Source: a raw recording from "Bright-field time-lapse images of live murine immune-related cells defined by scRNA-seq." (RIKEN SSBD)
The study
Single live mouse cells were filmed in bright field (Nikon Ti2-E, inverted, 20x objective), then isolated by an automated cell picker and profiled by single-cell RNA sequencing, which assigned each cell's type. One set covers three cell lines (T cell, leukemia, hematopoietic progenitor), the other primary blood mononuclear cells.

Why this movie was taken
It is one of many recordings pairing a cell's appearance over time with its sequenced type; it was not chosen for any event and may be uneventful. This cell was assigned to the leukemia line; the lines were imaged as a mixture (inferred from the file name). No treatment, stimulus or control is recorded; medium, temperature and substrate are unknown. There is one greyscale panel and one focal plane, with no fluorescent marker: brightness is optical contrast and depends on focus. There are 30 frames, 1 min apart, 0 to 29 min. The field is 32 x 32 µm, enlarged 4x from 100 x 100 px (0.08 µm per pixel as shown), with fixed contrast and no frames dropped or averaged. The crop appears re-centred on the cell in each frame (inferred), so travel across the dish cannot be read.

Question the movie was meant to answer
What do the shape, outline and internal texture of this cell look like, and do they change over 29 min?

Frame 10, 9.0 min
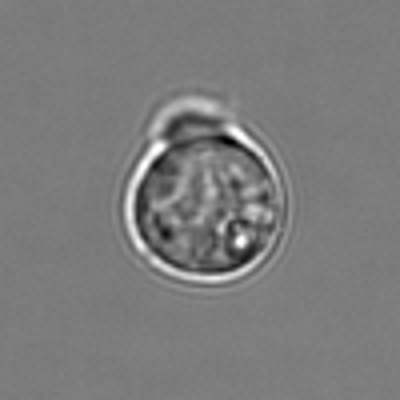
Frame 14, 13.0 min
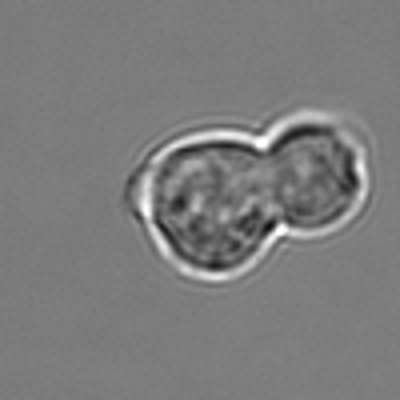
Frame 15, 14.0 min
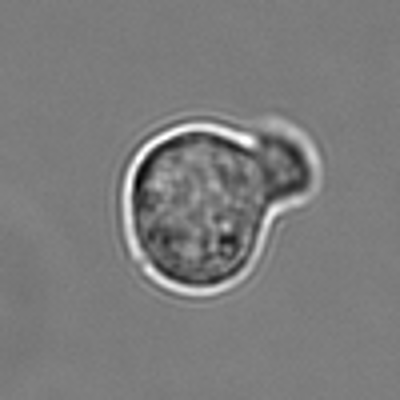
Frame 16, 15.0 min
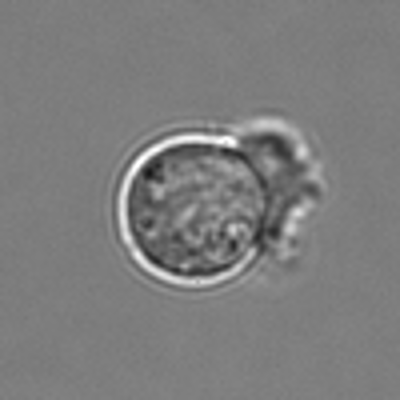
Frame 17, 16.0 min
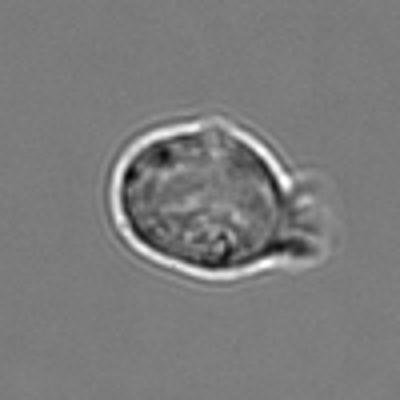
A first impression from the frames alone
Reversible extrusion of perhaps a quarter of the cell volume within about two minutes, with two opposite sites yielding together. Seen: a blurred bulge at 12 min becomes an 8 µm granular lobe on a 7 µm neck at 13 min, while a cap rises on the opposite margin. By 14 min most of the lobe and the cap are gone and the body has re-expanded. Treating both parts as spheres (an assumption), lobe plus 11 µm body gives about 960 µm3, close to a single 12.5 µm sphere, so squeezing without large volume change is plausible. Known: a contracting cortex can push cytoplasm through weak sites, and opposed polar bulges can exchange contents. Inference: this could be a brief global contraction or half of a two-pole oscillation. Whether the nucleus entered or blocked the neck is unknown. Early stress is also possible.

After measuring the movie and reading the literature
Leukemia cell briefly balloons out a large lobe
In one event in one mouse leukemia cell, a side lobe holding an estimated third of the cell appeared and largely shrank back within about two minutes, with no detectable change in total size; it looks like a large, reversible bleb of a known kind, but its cause was not tested.

What caused this event is untested: there is no actin, myosin, membrane, nuclear or death marker, no inhibitor, no depth, and only one frame a minute. What follows is one event in one of six movies.

A round mouse leukemia cell makes small protrusions in most frames. At 12 min a blurred bulge sits on its right side. At 13 min it is a large granular lobe joined by a broad neck; at 14 min it is a stub, which ruffles until about 17 min.

The contour gives a lobe of 8.4-9.4 um, a body of 10.4-11.4 um and a neck of 6.7-7.7 um. If both parts are symmetrical about the long axis, the lobe holds about a third of the volume. Summed volume is 1047, 1125, 1141 and 1154 um3 at 12 to 15 min, within a scatter of roughly 10%. The body's inscribed circle falls from 11.8 to 10.6 um and recovers to 11.4, though it also falls to 10.7 at 26 min in an elongated shape, so this alone is weak. The neck shows no seam. Together these favour one cell changing shape over an added cell.

Two opposite sites did not yield together. The left structure is present at 11 and 12 min, before the lobe, and is faint at 13 min. Nothing later swings to that side, so an oscillation has no support.

Could the processing have made it? Enlargement is fourfold, so the neck spans over 20 original pixels; frames are neither averaged, dropped nor duplicated. Re-centring hides travel but does not alter shape. The single plane matters more: part of the lobe was out of focus at 12 min, so growth may look faster than it was, and volumes rest on assumed symmetry.

No other movie (0 of 5) shows such a lobe on a round cell. Three of three other leukemia cells reach similar lobe fractions but are polarised; the one progenitor and one T-line cell opened stay near 1%. This is too few for a difference between lines.

The likeliest explanation is a large bleb or bleb-like lobe (about 75%, inferred). Blebbing cells are reported to keep their volume while the back retracts. The main rival is an actin-driven pseudopod or aborted polarisation (about 17%), supported by the later ruffles. The cell is intact and active 16 min later, against death or division.

The nearest paper opened reports bleb-like protrusions of leukemic T cells after microtubule loss; large blebs in round COLO 320DM cells are also known. Only the size without recorded treatment is left as new. The record does not mention it, and no source paper was found.

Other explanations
1) Actin-driven pseudopod or aborted polarisation, the neck being a constriction like that before the rear knob of sister cells: about 17%, and it may be mixed with blebbing. For: ruffles at 15-16 min, protrusions on the right in many later frames. Against: smooth bulbous outline.
2) Half-cycle of a two-pole cortical oscillation: about 3%. For: known for lymphoblasts without microtubules (title cited in PMC2808253). Against: one large excursion in 30 min, no return swing, left cap earlier and shallow.
3) Second cell attached or passing: about 2%. Against: no boundary at the neck; an added 391 um3 would raise the total by about a third, which the 10% scatter would show.
4) Lobe tilting into focus without flow: about 2% as the whole cause. Some of the apparent growth may be refocusing, as the 12 min bulge is blurred.
5) Cytokinesis or apoptosis: about 1%. Lobe reversed; cell intact and active 16 min later. Mild stress as a trigger is untested.
6) Splice, crop or enlargement artefact: under 1%; see the full report.

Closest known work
Nearest opened: PMC2808253, human leukemia T line CCRF-CEM. Same: leukemic lymphoid cells with bleb-like protrusions, dependent on Rho/ROCK. Differs: microtubules removed by nocodazole, chemokine-driven migration. It cites Bornens 1989 (lymphoblast cortex oscillation without microtubules) and Paluch 2005 (cortical breakage and shape oscillation), nearest to the two-pole idea; neither was read (Paluch 2005, PMC1366569, not in the open collection).
PMC9337749 (opened), bleb review: volume kept, back retracts, cortex reforms; no single lobe of a third of the volume in the passages read.
PMC3206950 (opened): large blebs in round, weakly attached COLO 320DM cells, induced by fresh serum; its focus is nuclear budding.
PMC7028084 (opened): Arp3-depleted T cells, blebs expand in 19 s and retract in 32 s, about 3 um and 2% of cell area; far smaller.
PMC4749172 (opened): spontaneously blebbing, weakly adherent rat Walker cells; electric field study.
PMC8982894 (opened): periodic cortical waves in mouse embryo cells; differs in being periodic.
PMC4328143 (not opened): stable blebs in zebrafish cells; persistent.
Left as new: only the size (about a third of the cell) in one leukemia cell with no recorded treatment, from a limited search.

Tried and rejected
The first outer-threshold mask followed diffraction rings and did not follow the neck; it was replaced by a halo-crest watershed, which fails at 11 min and follows defocused parts badly at 7, 9 and 10 min. The polar map uses an inscribed circle, so ends of elongated bodies also score (as at 14, 20, 26 min); only the left-cap angles checked by eye were used. The lobe measure finds the visible lobe (26%) and about 1% in two round cells, but cannot tell a bleb from a standing rear knob. Simultaneous opposed yielding, second cell, cytokinesis and splice were rejected. Nuclear position could not be read. No cause was tested.

